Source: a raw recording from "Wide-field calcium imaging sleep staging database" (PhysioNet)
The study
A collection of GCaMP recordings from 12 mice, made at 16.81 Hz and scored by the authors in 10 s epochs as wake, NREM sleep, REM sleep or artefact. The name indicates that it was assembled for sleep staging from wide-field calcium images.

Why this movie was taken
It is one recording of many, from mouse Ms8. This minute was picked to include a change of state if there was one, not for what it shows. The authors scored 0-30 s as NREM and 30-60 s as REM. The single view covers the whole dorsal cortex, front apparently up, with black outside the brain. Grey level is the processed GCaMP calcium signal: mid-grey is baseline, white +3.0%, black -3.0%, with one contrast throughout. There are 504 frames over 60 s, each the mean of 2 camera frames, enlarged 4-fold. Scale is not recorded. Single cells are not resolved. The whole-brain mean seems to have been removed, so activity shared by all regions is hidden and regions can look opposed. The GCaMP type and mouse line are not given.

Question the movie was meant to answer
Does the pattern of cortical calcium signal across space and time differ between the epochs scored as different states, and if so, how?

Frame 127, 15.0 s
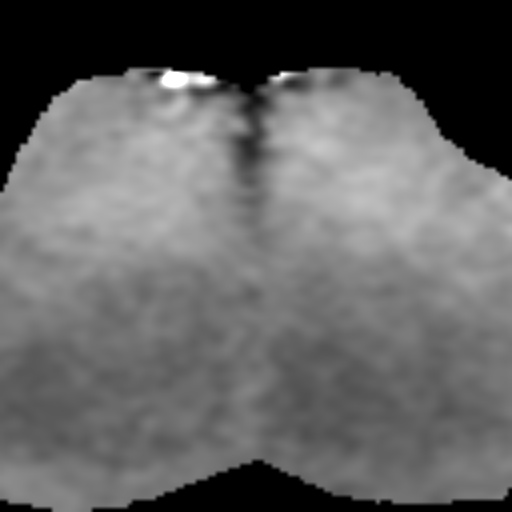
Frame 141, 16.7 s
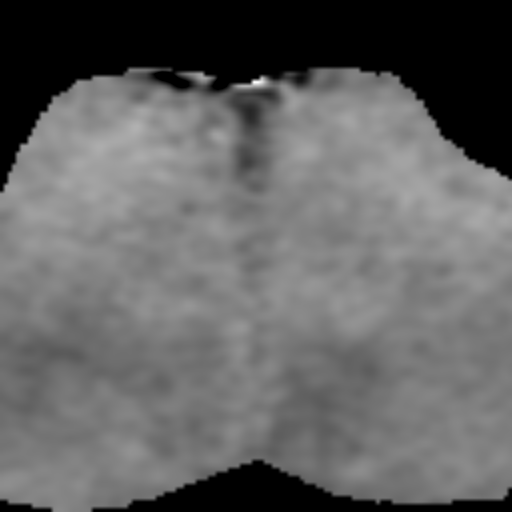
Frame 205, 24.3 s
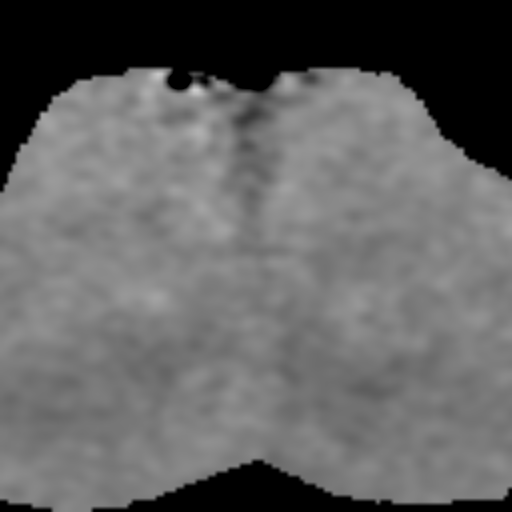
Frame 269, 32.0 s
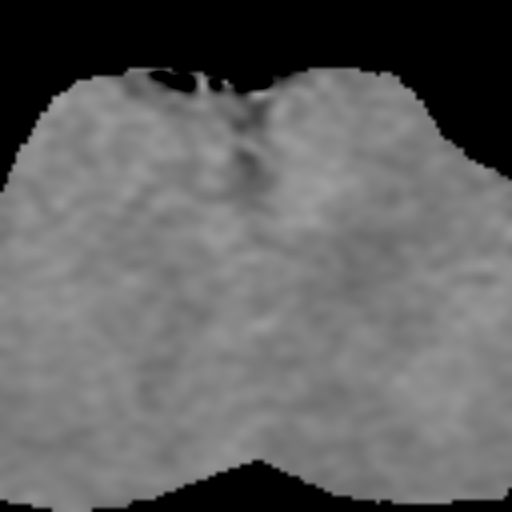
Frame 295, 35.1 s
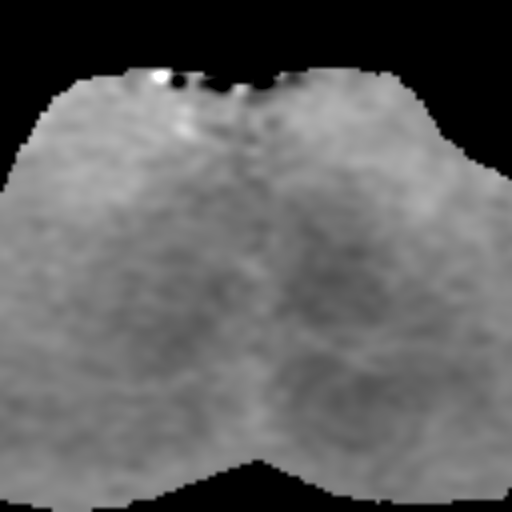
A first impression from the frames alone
Medial sensorimotor cortex leaves the frontal active group and joins the low group about 13 s before scored REM. Seen: the front-high phases at 7.2, 15.0 and 15.4 s include medial motor cortex and end at a roughly transverse border. From about 15.9 s medial sensorimotor cortex drops out. The later front-high phases (17.1, 29.0, 35.1 s) are oblique anterolateral bands with medial sensorimotor cortex low between them. The NREM front-high pattern therefore has two layouts, and the second continues across the scored boundary. Inference: the first sign of the coming layout may be a change in which areas are active together rather than in how active any one area is. Mean subtraction could shift the zero level but does not readily change the shape of the border.

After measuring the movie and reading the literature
Touch-movement cortex dims seconds before scored dream sleep
In two recordings of one mouse, the inner part of the touch and movement cortex became relatively dim about 4 to 5 seconds before the scored change to dream (REM) sleep, not 13 seconds, and this looks like a lower level of activity rather than areas regrouping.

Alignment on EEG, a restored whole-brain mean and a blood-volume channel are needed to settle this, and none is available; what follows rests on three NREM-to-REM minutes from two mice.

As this mouse passed from NREM to REM sleep, frontal cortex was sometimes relatively bright as a broad block including medial motor cortex, and sometimes only as two oblique anterolateral bands with medial sensorimotor cortex dark between them. Both layouts are real, and unsupervised sorting recovers them.

The timing does not hold. The oblique bands at 17.1 s were brief; the still frames missed the returns. Medial motor cortex rejoined at 17.7 s, lapsed at 18-20 s, and was included in 97% of 36 front-high frames at 20-26 s. Oblique phases also occurred at 2-3 s and 13-14 s. The lasting change comes at about 26 s: 0 of 17 front-high frames at 26-30 s are medial-inclusive. Medial somatosensory signal drops there by 0.52 (p=0.036; medial motor p=0.14), in both hemispheres. Seven of nine ROI positions agree on 26.1 s; two give 18.1 s. The lead is thus about 4 s, inside one scoring epoch and similar to the 3.6 s experts give a mouse NREM-to-REM transition (PMC13474266).

The interpretation, that areas regroup before they change in level, is not supported. A slow shift measured only in frames that are not front-high turns 60-63% of early front-high frames oblique, and removing it from late ones leaves 2-21%. Correlation between medial and anterolateral cortex did not change significantly (p 0.08-0.33). Against this, the oblique frames at 26-30 s survive removal of a 5 s mean, so a small change of coupling remains possible.

The drop precedes the boundary in 2 of 3 NREM-to-REM movies, both Ms8; in Ms8_fc6 it is not significant (p=0.12), and Ms2 falls only after the boundary. In movies without this transition 0 of 12 windows show so large a drop. The oblique layout alone, however, is common in Ms8_fc1, whose minute has no REM, so it does not announce REM.

The best account (about 65%, inferred) is that medial sensorimotor cortex begins falling to its REM level a few seconds before the scorer's boundary. This fits PMC9653484, where sensorimotor cortex is relatively low in REM-like maps and such maps build over the 20 s before REM. Left as new is only that anterolateral cortex holds its level meanwhile, seen in one mouse. Mean removal cannot create that local difference, but uneven residual blood signal could.

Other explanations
1. Ordinary NREM wandering that happens to fall before the boundary, about 20%. For: oblique phases at 2, 13 and 18-20 s and in Ms8_fc1, which has no REM in its minute; Ms2 negative. Against: persistence from 26 s into REM; 0 of 12 windows elsewhere with so large a drop.
2. True regrouping of areas (the reader's inference), about 5%. For: MM-AL correlation falls from +0.25 to -0.22 (5 s high-pass) and the 26-30 s oblique frames survive detrending. Against: not significant; correlation was as negative at 10-13 s; level change accounts for most of it.
3. Processing or residual blood-volume signal, about 10%. Mean subtraction moves every pixel equally, so it cannot make medial cortex fall relative to anterolateral cortex, but it sets which areas cross grey and can make P and RSP appear to rise when MS falls. A regionally uneven blood-volume change could give a slow local decrease; not testable here. The abstract of PMC7758068 reports large blood-volume increases in sleep.

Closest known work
PMC9653484 (opened), the nearest: cortex-wide Thy1-GCaMP6s imaging of mouse sleep with global signal removed. Same: somatosensory cortex most active in NREM and motor cortex suppressed in REM; NREM swings between a REM-like map (medial network high, somatic sensorimotor network low) and an opposing map tied to the anterolateral network; REM-like maps rise linearly in the 20 s before scored REM (r=0.81, 15 recordings, 5 mice). Captions of Figs 5c,e and 6a suggest these are plotted. Different: one occipital-dominated axis; the passages read do not describe medial sensorimotor cortex falling while anterolateral cortex stays high. That detail is what is left as new.
PMC13474266 (opened in part): EEG/EMG experts annotate mouse NREM-to-REM transitions as 3.57 +/- 0.33 s long, the longest type, with moderate-to-low agreement. The 4 s lead is similar to that.
PMC7758068 (not opened, abstract): blood volume rises in NREM and REM; relevant to the residual blood signal only.

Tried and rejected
A lasting switch at 15.9 s: rejected, as 97% of 36 front-high frames at 20-26 s are medial-inclusive, though 2 of 9 ROI positions put a step at 18.1 s. Regrouping by sliding 5 s correlations: MM-AL swings between about -0.6 and +0.6 with no step at 15.9 s. Oblique layout as specific to the approach of REM: rejected, present in Ms8_fc1 wake and NREM. First version of the level test was partly circular; replaced by a shift from non-front-high frames. My first idea that the medial drop precedes any occipital rise: dropped after a check. Repeated frames, saturation and global-mean drift: rejected. Template matching in Ms2 and Ms9 was not used because the fields are not aligned; fixed ROIs there are approximate.

